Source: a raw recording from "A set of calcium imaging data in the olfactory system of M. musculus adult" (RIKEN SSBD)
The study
In vivo two-photon GCaMP imaging of the adult mouse olfactory system, from sensory neuron cell bodies and their axon terminals in glomeruli to mitral/tufted (M/T) dendrites and cell bodies. The collection compares activity during nasal airflow (natural breathing, artificial sniffing or continuous flow) and during odors at several dilutions.

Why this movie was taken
It is one recording of many, of M/T cell bodies expressing GCaMP3 in the olfactory bulb of an anesthetized mouse. No odor is listed; the airflow condition is not stated and sniff times are unknown. Both panels show the same 394 x 103 µm field, about 0.99 µm per displayed pixel. Top: fluorescence in gray, fixed contrast, gamma 0.8, lightly smoothed. Bottom: dF/F against the whole-movie mean, 3 µm blur: black no change, red +12%, yellow +32%, white +60% or more, blue -10%, cyan -20%. The 168 frames, 0.119 s apart, cover 10.0 to 29.9 s of a 120 s recording. Motion and bleaching are uncorrected and detector offset is not subtracted, so drift can mimic signal and dF/F is relative to an average, not a resting baseline.

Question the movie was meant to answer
Without a listed odor, does fluorescence in the M/T cell body field change over time, and if so where and when?

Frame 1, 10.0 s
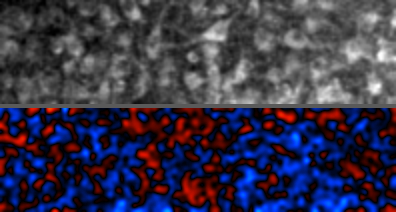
The mitral/tufted (M/T) cells are the output neurons of the olfactory bulb. Each typically sends an apical dendrite to one glomerulus, where sensory axons excite it with glutamate, and lateral dendrites through which granule cells inhibit it. Spiking opens voltage-gated calcium channels, and calcium binding brightens GCaMP3. One spike gives little signal and decay takes several hundred milliseconds, so the somatic signal mainly reports bursts. Sensory neurons also respond to airflow pressure, so M/T cells can be driven without odor, on top of intrinsic firing and cortical feedback. This recording probes such activity, although sniff times are unknown.

Many somata crowd this plane, several with dim centers, as expected when GCaMP3 is excluded from the nucleus. One large, angular cell near the middle tapers into processes on two sides, probably dendrites. Its brightness may reflect expression as much as calcium.

No cell is clearly in a strong transient now: dF/F is a fine mosaic mostly within about 10% of the movie mean, much of it probably photon noise. Slightly raised patches lie over a few somata below the large cell, while much of the neighboring tissue to their right is slightly below its mean. That could be weak activity, a quieter moment, or drift; later frames must decide.

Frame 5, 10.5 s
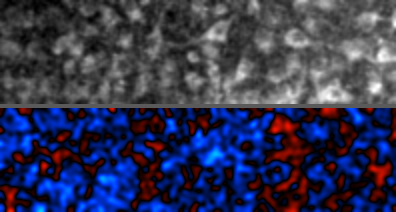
The M/T cells show no burst over this half second, only small changes. The soma below the large angular cell starts about 5% above its mean and returns to it over about 0.4 s. GCaMP3 could follow such a decline as calcium clears, but a rise this small is close to the noise, so it is weak evidence for firing.

The large cell falls to about 6% below its mean at 10.5 s, deeper in places, as the whole field dips by about 2%. Its center looks dimmer against the cytoplasm, but in one frame that contrast varies this much from photon noise alone, so a change of focus is not established. Less shared drive or slight tissue movement could both contribute.

The ring-like cell right of the large cell climbs from about 5% below its mean to about 7% above it by 10.4 s, with weakly raised tissue around it, and partly falls back by 10.5 s. Much of the left half lies slightly below its mean. Subthreshold or sparse firing could be hidden beneath these fluctuations.

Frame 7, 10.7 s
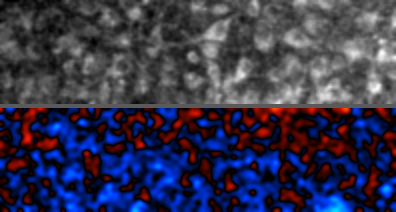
The M/T cells still show no calcium transient, and the field stays about 1-2% below its mean. The large cell recovers only partly from its dip at 10.5 s, remaining 2-4% low. The soma just beneath it returns to its mean from about 11% below, while the spindle-shaped cell to its left slips to about 4% below. These somata change by different amounts and in different directions, as separate weak activity could produce, but single-frame changes of this size are also close to photon noise. Nuclei that look crisper or more filled for one frame are no better evidence, so a focal shift is possible rather than shown.

The bright somata near the lower right edge fall over two frames to about 10% below their mean, the largest local change here. Less calcium entry, inhibition by granule cells, or tissue moving up or down through the plane could each cause that, and two frames cannot separate them. A few cells along the upper right edge are weakly raised while much of the lower field is low. This pattern is too brief to be called activity.

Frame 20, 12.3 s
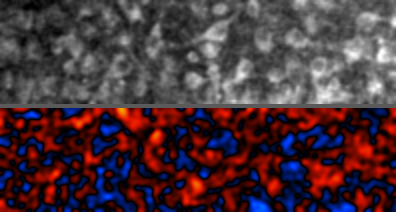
The M/T cells now give their first changes shaped like weak calcium transients. Averaged over its soma, the ring-like cell right of the large cell builds from about 4% above its mean at 11.0 s to about 10% at 11.3-11.4 s and is near its mean by 11.7 s. The soma below it follows a similar course. A rise and fall over more than half a second fits a few spikes filtered by GCaMP3, perhaps from shared drive.

The spindle-shaped cell and the soma below the large cell then climb together from 11.9 s, reaching about 8% and 10% by 12.3 s. A soma at the upper edge, well left of the large cell, is also about 10% raised. Whether they decay slowly will test for calcium. Sideways tissue movement is under half a micrometer, enough to change a soma's average by only about 1%; movement through the focal plane is harder to exclude.

The field as a whole also rises and falls, but only by about 2%: up at 11.4 s, near or below its mean until 12.0 s, then up again. Airflow- or breathing-linked calcium and pulsation could both cause that, and two rises do not establish a rhythm.

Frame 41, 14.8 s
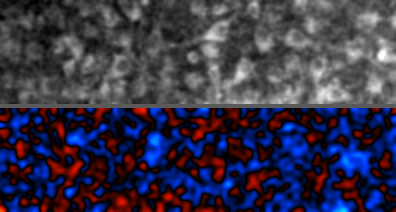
The spindle-shaped cell and the soma below the large cell complete the test set at 12.3 s. Their rises fall over about 0.4 s, through roughly 3-4% at 12.6 s to below their means by 12.7 s. That gradual decline fits calcium clearing. Both cells rise together again, by about 6-7%, at 13.7 s and sink to 5-9% below their means by 14.8 s. A broad soma near the right edge follows nearly the same course, so these three M/T cells may share drive, although so few cycles could agree by chance. Movement through focus cannot be excluded, yet neighboring cells follow other time courses.

The soma just beneath the large cell has its own rise, to about 10-13% at 12.5-12.6 s, and falls below its mean by 13.1 s. The upper-edge soma to the left stays mostly 5-10% raised through 13.7 s and again at 14.3-14.6 s, as repeated weak firing could produce.

The whole field swings by only 1-3%, high at 12.6 s and low at 13.1 s, then up and down about every 0.4 s. That pace fits breathing, which runs at 2-4 Hz in anesthetized rodents (PMC7378796), but it could act through airflow-driven calcium, through tissue movement, or both.

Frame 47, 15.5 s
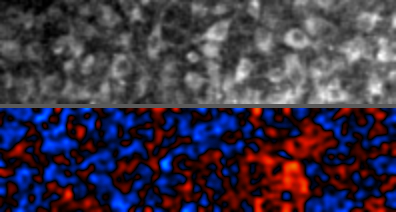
A group of M/T cells to the right of the large cell starts the strongest local rise of this interval. The soma below the ring-like cell reaches about 11% above its mean at 15.5 s, locally 20-25%, and the ring-like cell itself climbs over three frames from its mean to about 6%. Both were below their means at 15.1 s. Synaptic drive to a few neighboring cells, with calcium accumulating over successive spikes, could produce such a confined and still growing rise. Its decay will show whether GCaMP3 kinetics fit.

A small soma nearer the upper right edge has been raised by about 4-7% since 15.0 s, so it may share this activity. The large cell, raised by about 6% at 15.0 s, is slightly below its mean by 15.5 s, as is much of the left half. Changes this local are not expected from tissue moving sideways together, and the sharper look of a nucleus in one frame is within photon noise. A small movement through the focal plane remains possible. The wider field fluctuates by only about 1-2%, too little to establish shared activity.

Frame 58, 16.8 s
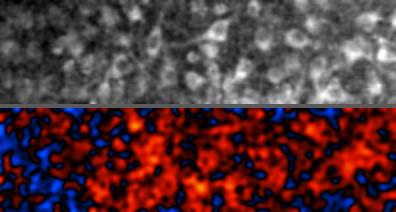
The ring-like cell and the soma below it complete a calcium-like rise. Both reach about 12% at 15.6 s, stay near 8-11% until 15.9 s, strengthen again at 16.3 s and decline to a few percent by 16.8 s. The added signal follows the cytoplasm of the ring-like cell, with no matching loss along one side, as calcium entry predicts and a sideways shift does not. The small upper right soma peaks at about 13% at 15.6-15.7 s and fades by 16.1 s, so several neighboring M/T cells were probably driven together.

A second set of cells now rises. The soma below the large cell and the spindle-shaped cell climb together to about 14% and 12% at 16.8 s, joined by the broad soma near the right edge, as around 12.3 and 13.7 s. The upper-edge soma left of the large cell has reached about 15%. This recurrence strengthens the case for shared drive to the first three.

Across the whole field the rise at 16.8 s averages only about 3%, although scattered spots exceed 10%. Weak shared input to somata and dendrites could cause it, but tissue pulsation could too.

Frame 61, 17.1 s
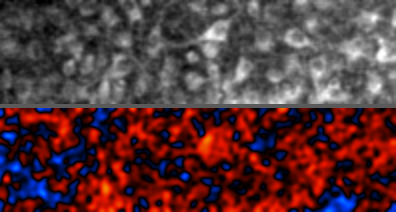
The soma below the large cell and the spindle-shaped cell keep much of their calcium-like rise and lose it gradually. The first falls from about 14% at 16.8 s to 10%, 9% and then 5% by 17.1 s, and the spindle cell declines in parallel. That slope fits calcium clearing and leaving GCaMP3 after a few spikes.

The large cell has been building since 16.7 s, apart from a dip at 17.0 s, and now reaches about 11% across its soma. The signal is locally 20-25% where the long process leaves, and that process is also about 6% raised. Calcium entering the soma and proximal dendrite together would look like this; movement through focus could accentuate one edge. The soma just beneath it stays 6-8% raised, as does the ring-shaped soma on the left. Slow decay in these cells would favor firing.

The field remains about 2-4% above its mean, with a shallow dip at 17.0 s. Swings this brief are superimposed on the slower cellular rises and so do not argue against calcium in them. Shared breathing-linked drive or tissue pulsation could cause them.

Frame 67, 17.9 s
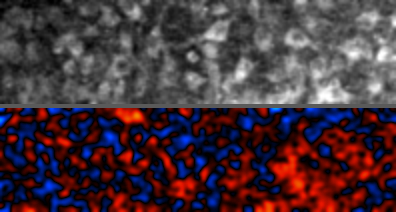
The large cell passes the persistence test set at 17.1 s. Its rise of about 11% declines through 9% and 4-5% to its mean by 17.7 s, and its long process fades over the same time. A decay of roughly half a second across soma and dendrite fits a few spikes followed by calcium clearance. The soma just beneath stays 6-13% raised until 17.6 s and then drops; the ring-shaped soma on the left also stays raised until then. Shared drive to these two is possible, but one episode is weak evidence.

Two places remain active. The soma near the upper edge, left of the large cell, has stayed about 7-16% above its mean since 16.5 s apart from a dip at 17.0 s, peaking at 17.7 s. The ring-like cell and the soma below it hold a steady 5-7% and grow slightly, to about 10% in the lower soma. Repeated spiking could sustain such levels.

The shared field signal drops at 17.4 s, recovers at 17.5-17.6 s and falls again at 17.7 s, continuing the swing of a percent or two about every 0.4 s. Airflow-linked input and pulsation both remain possible causes.

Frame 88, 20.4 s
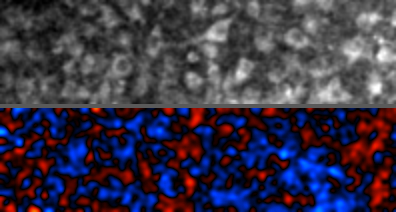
The ring-like cell gives the longest calcium-like rise so far. From its plateau near 7% it climbs to about 11% at 18.4-18.9 s, then declines over roughly a second through 5% at 19.2 s and 3% at 19.5 s, to below its mean by 20.0 s. The soma below it and a patch at the lower edge share much of this course, reaching 11-14%, although the lower soma dips at 18.7 s. Repeated spikes could load calcium for over a second, and similar timing suggests shared drive, perhaps through one glomerulus. Neuropil passing between neighbors could also link them. Movement through focus is not excluded, but distant cells do not follow this time course.

A soma at the upper edge, just above the large cell, rises to about 15% at 19.0 s and fades by about 19.8 s, so brief firing there is plausible. The upper-edge soma farther left falls below its mean by 18.7 s, ending its activity.

The field is about 2% raised at 19.0 s and slightly low at 20.0 s. By 20.4 s the former patch is about 3-5% below its mean on average, while somata near the lower right edge begin to brighten. Granule-cell inhibition need not be invoked.

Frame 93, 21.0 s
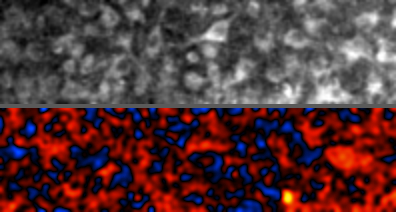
A small M/T soma near the lower edge, right of the middle, gives the strongest calcium-like rise yet. Averaged over the soma it reaches about 9% above its mean at 20.5 s, dips at 20.6 s, then climbs through 15% at 20.7 s to about 20% at 20.8-21.0 s, with roughly 30% at its brightest part. It rises before the surrounding field does, while the bright group beside it is below its mean. Stepwise calcium entry from several spikes would build up this way. The brightening fills one soma without a matching loss beside it, so a sideways shift is unlikely; a profile moving vertically into focus remains possible. A slow decay in place would favor firing.

The wider field is mixed or slightly low through 20.8 s, then rises within one frame by about 3% on average. The broad soma near the right edge reaches about 12% in the same step, locally more, and a soma near the lower right edge has been raised by 5-7% since 20.2 s. Shared input could explain the common step, as could pulsation, but the lower-edge soma's earlier start points to drive of its own.

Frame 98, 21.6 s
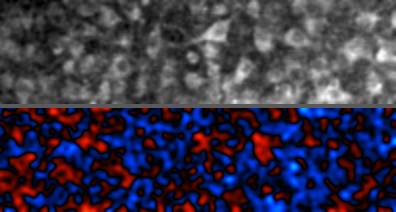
The small soma near the lower edge passes the test set at 21.0 s, making it the strongest candidate for a real calcium transient. It stays in place and fades over successive frames, from about 20% above its mean through 18%, 15% and 10% by 21.3 s, to near its mean at 21.4 s. A build-up and decay spanning about a second fits a short burst, with calcium being cleared and leaving GCaMP3. Slow movement through focus remains possible, but would be expected to change nearby cells as well.

The broad soma near the right edge follows the same kind of course, from about 12% at 21.0 s through 8% at 21.2 s to near its mean by 21.4 s, so weak firing there is plausible. The soma near the lower right edge, raised since 20.2 s, also fades by about 21.4 s.

The wider rise is smaller and less steady. It averages about 2% at 21.1 s, nearly vanishes at 21.2 s, returns at 21.3 s and ends below the mean by 21.6 s, the right half lowest. A pale soma to the large cell's right ends weakly raised, by about 5%. It may be starting a small rise of its own.

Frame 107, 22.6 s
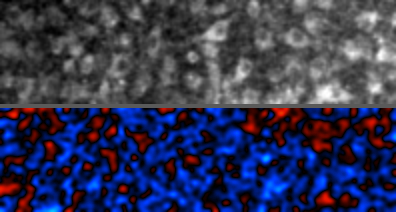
A group of bright M/T somata near the lower right edge gives another plausible calcium rise, lasting about as long as that of the small soma at 21.0 s. It begins by 21.8 s, builds through 7-8% at 22.0-22.1 s to about 14% at 22.3 s, locally near 30%, and declines through 8% and 7% to about 3% at 22.6 s. The added signal covers the somata without a matching loss along one side. That argues against a sideways shift, which would change these bright cells by only about 1%. The gradual decay fits a few spikes in one or two cells, perhaps on top of shared input. Movement vertically through focus is not ruled out.

The broad soma near the right edge rises with the group, to about 7-9% at 22.1-22.4 s, before falling to its mean. A small soma nearer the upper right edge rises afterward, to about 9% at 22.5 s, for only a frame or two. These overlapping but different time courses suggest separate or partly shared drive rather than one common displacement.

The field as a whole is weakly raised at 22.1 s and ends about 2% below its mean, continuing its small swings.

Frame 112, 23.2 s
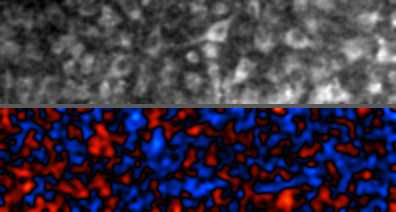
The soma just beneath the large cell gives a small rise that outlasts the field's swings. It is about 6% above its mean at 22.9 s, 3% at 23.0 s, 7% at 23.1 s and 3% at 23.2 s, so it is raised for several frames rather than one. The ring-shaped soma on the left rises over the same time, to about 5-6% at 23.0-23.1 s. These two also rose together at 16.9-17.6 s, so shared drive is possible, although two episodes could coincide by chance.

The lower right group keeps a faint rise of about 2-5% through 23.0 s, then is near its mean. That slow tail modestly supports a few spikes there. A small soma near the lower edge, right of the middle, where the clear transient occurred near 21 s, reaches about 12% at 23.2 s, locally 25%, and still needs to show a decay. The spindle-shaped cell stays about 4-6% below its mean.

The field as a whole is about 2% low at 22.7 s, near its mean at 22.9 s, low again at 23.1 s and near it at 23.2 s. Weak breathing-linked drive and tissue pulsation both remain possible.

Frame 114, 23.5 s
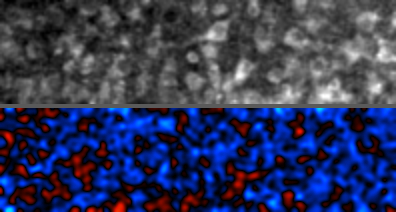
The M/T field reaches its lowest level so far. It falls from near its mean at 23.2 s to about 3% below at 23.3 s and stays there at 23.5 s, with the lower middle dropping most. Weaker shared drive might contribute, but so broad a drop in one frame is faster than most GCaMP3 decay. It is similar in size to a downswing of the recurrent field fluctuation, here added to a slow decline, so tissue pulsation or bleaching may contribute.

The large cell is about 5% below its mean at 23.5 s, and the soma beneath it and the ring-shaped soma on the left have both fallen about 4% below theirs, ending their shared weak rise. This is compatible with calcium clearing after a few spikes. The round dark gap left of the large cell, perhaps a vessel or an unlabeled cell, is not enough to establish a change of focus.

The small lower-edge soma raised at 23.2 s drops in one frame from about 12% to 2%, then shows 4%. That is much faster than its decay after 21.0 s, so a burst is less likely. No soma now stands out as active.

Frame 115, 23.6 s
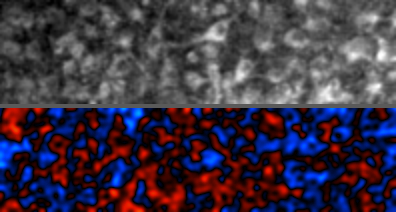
The M/T field leaves its quiet phase within a single frame. It had averaged about 3% below its mean and is now close to it, a mixture with weak rises across the lower middle that average about 3%. Renewed shared drive could load calcium into somata and neuropil this fast, but the step is also what an upswing of the field's rapid fluctuation would give, and only one frame supports it.

The soma just beneath the large cell falls to about 9% below its mean while tissue below it rises. Opposite changes in neighbors could come from a small displacement, from noise, or from local inhibition by granule cells; one frame cannot tell them apart. The large cell itself is back near its mean, and the spindle-shaped cell reaches it from about 5% below.

The large cell's nucleus looks dark and its long process, probably a dendrite, can be traced toward the spindle-shaped cell. Such detail comes and goes with photon noise from one frame to the next, so it does not by itself show that the focal plane moved. No soma stands out as bursting. A lower-middle rise that persists and fades gradually would favor calcium.

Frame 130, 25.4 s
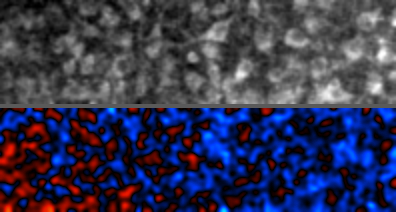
The M/T field settles about 1% below its mean, but two places on the right give calcium-like rises. A profile at the right edge is raised by about 9-14% from 24.0 to 24.8 s, then falls to about 3% by 24.9 s. Holding for most of a second fits repeated calcium entry. Sideways movement across the field border is small, under half a micrometer, but the cell is cut by the border, so confidence is limited.

The bright lower-right group raised at 22.3 s rises again, to about 8-10% at 24.8-24.9 s, and fades through 5% at 25.0 s to its mean by 25.2 s. This second rise with a similar gradual fall favors a few more spikes there. A soma in the upper left part of the field is also raised by about 5-7% at 24.5-24.8 s.

The lower-middle rise of 23.6 s flickers at 1-3% and does not persist. The whole field is weakly raised at 24.8 s and about 2% low at 25.0 s, another brief swing. By 25.4 s the large cell is about 8% below its mean and the right half is lower than the left. Less firing or movement through focus could explain that.

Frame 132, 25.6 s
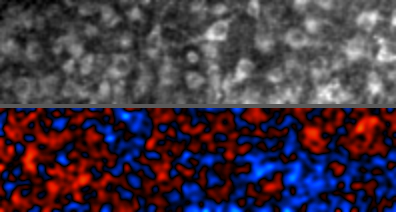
Three M/T somata along the upper right, beginning just right of the large cell, rise together as the field recovers. The one at the upper edge reaches about 9% above its mean at 25.5 s and stays near 7% at 25.6 s, while the two farther right climb through 4-5% to 8-9%. All three were at or below their means at 25.4 s. Shared synaptic drive could load calcium into them at once, and their persistence into a second frame makes noise less likely. They lie close enough that a local displacement could also contribute; gradual fading would make firing likelier.

The left third is only about 1-2% above its mean on average, with stronger spots that keep shifting. This weak rise over three frames is compatible with shared drive to somata and the neuropil between them, but also with the recurrent field fluctuation. Tissue around and right of the elongated soma is slightly low, and the large cell has returned close to its mean.

Changes in how ring-like the small cells look are no larger than photon noise, so they do not show that the plane has shifted.

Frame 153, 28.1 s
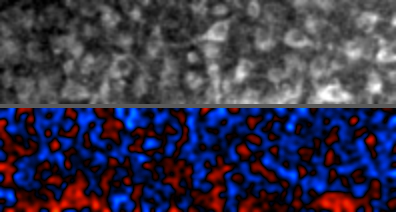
The bright lower-right M/T somata give a further calcium-like rise. They reach about 7-11% above their mean at 26.7-27.1 s, locally 25-30%, and decline unevenly to about 2% by 27.6 s, then rise again to about 8% at 28.1 s. Similar rises peaked at 22.3 and 24.9 s, so intermittent firing is plausible. The signal covers whole somata; a sideways shift would change their average by only about 1%, although movement through focus could contribute.

The ring-like cell and the soma below it fall together to about 8-10% below their means near 27.0 s and again at 27.6-27.8 s, and the soma beneath the large cell falls about 13% at 27.6 s. These are drops below averages that include earlier active phases, so they may show less firing. Granule-cell inhibition or defocus could also contribute.

The upper right somata are near their means at 25.7 s, too quickly to make a convincing burst, and rise together once more, by about 7%, at 26.3 s. Much of the field is about 1% below its mean from 26.9 to 28.1 s. Calcium clearing and bleaching could both lower it, with the small rapid swings continuing.

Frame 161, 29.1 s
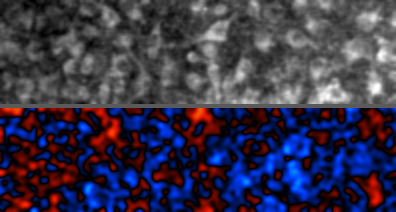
Two separate M/T somata give calcium-like rises that begin together. The one at the upper edge just left of the large cell jumps to about 15% above its mean at 28.7 s, locally more, and is still about 12% raised at 29.1 s. The one near the lower right edge climbs from 28.4 s, reaches about 13% at 28.7 and 28.9 s and is at 8% by 29.1 s. Brief firing is plausible in both. Their separation makes one local displacement unlikely, though the common start may be chance.

The large cell rises by about 6-7% at 28.6-28.7 s and falls through 3% to near its mean by 29.1 s, and its dendrite shows a similar, noisier rise. This is compatible with a weak calcium signal in both parts, although movement could accentuate one edge. A soma in the upper left of the field begins to brighten, reaching about 8% by 29.1 s.

The field itself rises by only about 1% at 28.6 s and is slightly low by 29.1 s, another small shared swing. The ring-like cell and the soma below it stay about 5-8% below their means. Less firing, inhibition or defocus could explain this.

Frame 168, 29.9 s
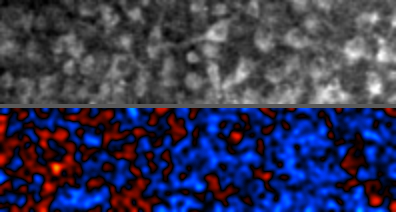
The M/T cells end with three local rises fading in place. The upper-edge soma just left of the large cell declines from about 12% at 29.1 s through 7-9% at 29.2-29.4 s to 3% by 29.5 s and its mean by 29.8 s. A decay of most of a second fits calcium clearing after a few spikes. The small lower-right soma fades over much the same time. A soma in the upper left peaks at about 11% at 29.3 s and is near 2% by 29.6 s. Slow movement through focus is not excluded, but these cells lie far apart.

The right half recovers to its mean at 29.3 s and ends about 4% low, while the left stays near its mean. The ring-like cell and the soma below it are lowest there, about 6-8% below their means, as fading drive, bleaching, or defocus could produce. The large cell stays near its mean before a slight final drop.

Overall, fluorescence does change without a listed odor: individual somata show rises of roughly half a second to several seconds, above a weak, fast swing shared by the field. The small lower-edge soma near 21 s is the clearest candidate for firing. Airflow cannot be assigned as the cause without sniff times.

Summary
Mitral/tufted (M/T) cells carry olfactory bulb output. Sensory axons excite their apical dendrites in glomeruli, granule cells inhibit them, and spiking lets in calcium that brightens GCaMP3. Sensory neurons also respond to airflow, so these cells can be driven without odor.

Here individual somata showed weak rises, usually 6-15% above their mean and lasting about half a second to a second, at different times. The ring-like cell and the soma below it rose at 15.4-16.5 s and stayed raised, unevenly, until about 19.5 s. One small lower-edge soma climbed to about 20% (30% at its brightest) by 21.0 s and faded by 21.4 s. The bright lower-right group rose near 22.3, 24.9, 26.7-27.1 and 28.1 s, and two separate somata rose together at 28.7 s. The field as a whole changed by only 1-3%, swinging about 2.6 times a second over a slower rise at 15.5-19.5 s. Sideways tissue movement was under half a micrometer.

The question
Yes: fluorescence changes without a listed odor, at two scales. Locally, somata brighten and fade in place, most clearly the lower-edge soma at 20.5-21.4 s and the ring-like group at 15.4-19.5 s. The added signal fills the soma, with no matching loss along one side, and different cells follow different time courses. Sideways movement of the size present would change a soma's average by only about 1%. Calcium is therefore the likelier cause, although movement through the focal plane cannot be excluded without a reference marker. Across the field, the swing is small and regular, and may be breathing-linked calcium, pulsation, or both. Without sniff times, no change can be assigned to airflow.

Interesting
1. One small soma rose and faded near 21 s, before and apart from the changes around it. It probably fired a short burst of its own. Moderate confidence: it happened once this clearly. In anesthetized rats, blocking the olfactory nerve left spontaneous bulb unit activity largely unchanged (PMC3166066), so nasal input need not be the source. Traces from the full 120 s, or cell-attached recording, would test this.

2. The field's fluorescence and its tiny sideways displacement share a rhythm near 2.6 Hz, steady in all four 5 s quarters. This matches breathing in anesthetized rodents, 2-4 Hz, to which M/T cells lock even without odor (PMC7378796). At 8.4 frames per second a heartbeat near 5.8 Hz would look the same. I am fairly confident of the rhythm, not of its cause. Recording respiration and ECG alongside a calcium-insensitive red marker would separate them.

3. Some M/T cells rose together: the ring-like cell with the soma below it, and the spindle-shaped cell with the soma below the large cell at 12.3, 13.7 and 16.8 s. They might share input, perhaps from one glomerulus. Low confidence: these two pairs agree only slightly better than expected by chance, other pairs do not, and neuropil can link neighbors. The full recording, then tracing apical dendrites or stimulating single glomeruli, would test it.

